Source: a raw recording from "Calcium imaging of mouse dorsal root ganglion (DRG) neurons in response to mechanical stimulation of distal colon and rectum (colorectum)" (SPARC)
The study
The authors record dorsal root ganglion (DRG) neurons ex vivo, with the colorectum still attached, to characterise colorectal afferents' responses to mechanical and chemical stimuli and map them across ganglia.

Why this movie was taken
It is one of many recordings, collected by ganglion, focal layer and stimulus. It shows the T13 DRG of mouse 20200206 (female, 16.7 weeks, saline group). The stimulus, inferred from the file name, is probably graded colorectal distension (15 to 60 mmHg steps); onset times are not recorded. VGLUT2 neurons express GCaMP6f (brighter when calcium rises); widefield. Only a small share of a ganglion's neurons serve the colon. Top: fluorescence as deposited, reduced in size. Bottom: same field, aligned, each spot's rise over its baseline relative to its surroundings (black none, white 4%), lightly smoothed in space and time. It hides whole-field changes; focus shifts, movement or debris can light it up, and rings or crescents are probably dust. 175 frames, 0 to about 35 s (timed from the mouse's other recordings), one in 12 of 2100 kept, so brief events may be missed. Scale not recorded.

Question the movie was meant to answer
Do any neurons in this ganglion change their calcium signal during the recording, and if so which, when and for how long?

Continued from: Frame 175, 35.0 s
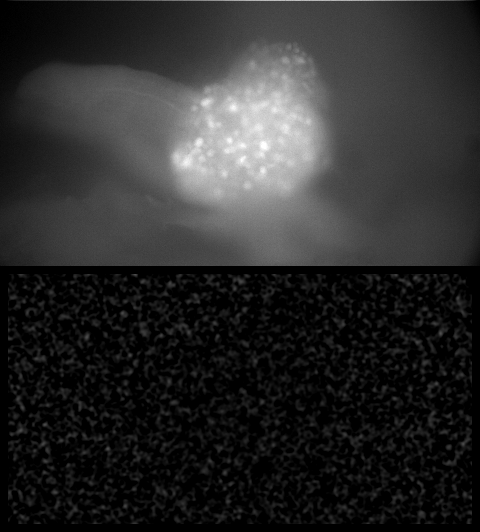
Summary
The T13 ganglion's sensory neurons carry spikes from peripheral endings to the spinal cord. Spikes that invade a soma open calcium channels, so GCaMP6f brightens, then dims as pumps and stores clear the calcium. Only a handful of the many visible somata did this clearly.

The first neuron was already raised at 0 s, fell to less than half by 3.5 s, then stayed at or above the display ceiling from about 5.2 to 17.9 s, waning from about 15.3 s and fading by 21.3 s. The mid-ganglion neuron began to rise at about 6 s, peaked near 14-15 s, and loaded calcium again at about 19.3-23 s and 25.7-26.4 s before fading by 29 s, with a small residue. A lower-margin neuron rose from about 6-7 s, was strongest until about 17 s and kept a small residue to about 33 s. A fourth neuron between the mid-ganglion and first cells was weakly raised from 13.5 to 19.5 s and briefly near 24.5 s. A far-side neuron flashed five times, near 1.3, 8.1, 23.1, 27.4 and 33.9 s, each for under about a second. Probably these were spikes or spike trains, but spikes were not recorded.

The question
Yes. Two neurons changed strongly, for many seconds: the first from before 0 s to about 21 s (compare 0.0, 7.4 and 18.9 s with 35.0 s) and the mid-ganglion neuron from about 6 to 29 s in three build-ups. The lower-margin and fourth neurons changed more weakly (both visible at 14.9 s). The far-side neuron's events are small but repeat in one place (8.0 and 33.8 s). Movement or dust arcs at 25.3-30.2 s (26.4 s shown) are not responses.

The movie answers this partly. The first onset precedes recording, peaks are clipped, steady or whole-field changes are hidden and brief events may be missed. Without stimulus times, no cell can be called distension-sensitive. In a recording of the same layer under mucosal shear, the mid-ganglion, lower-margin and far-side neurons were active too, with different onsets, so their activity is not specific to this stimulus; the first and fourth stayed silent there.

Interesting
1. The mid-ganglion neuron loaded calcium in three build-ups, with peaks roughly 7 and 4-5 s apart, and was also active for many seconds under shear. It could be an afferent sensitive to both stretch and shear, a class described in lumbosacral ganglia (PMC6513768), or be firing spontaneously. Colon contraction is a less likely source if the bath contained nifedipine, as in that work. Confidence is moderate for repeated build-ups, low for rhythm or class. Test: record soma spikes and colonic pressure together, then cut the nerve.

2. The far-side neuron fired five brief, similar-sized transients here and five in the shear recording. Irregular events at the same rate under both stimuli suggest ongoing spontaneous firing. Confidence is high for the events, moderate for the cause. Test: record without stimulus, and block the nerve.

3. The first, fourth, mid-ganglion and lower-margin neurons lie roughly in a line and were raised together at 14.9 s. Neighbours could be coupled through satellite glia, or neurons serving one target could be grouped. Confidence is low: onsets differ, the mid-ganglion and lower-margin cells' rapid fluctuations are no better matched than chance, and dye coupling was absent in 3-month-old mice (PMC9916822). Test: compare their spacing with randomly chosen somata across recordings, and retrogradely label colon afferents.

4. The first neuron stayed at the ceiling for more than 12 s, then took about 6 s to clear from 15.3 s, without a clear rebound, slower than the 1-2 s usual for DRG somata after spikes (PMC6513768). This could be spiking that tapered off, or prolonged store release. It is unusually small, about half a typical soma's width, and invisible at rest, so its identity as a neuron is probable rather than certain. Confidence is high for the persistence, low for the mechanism. Test: apply tetrodotoxin (with a Nav1.8 blocker, since many nociceptors resist it) or deplete the ER stores.

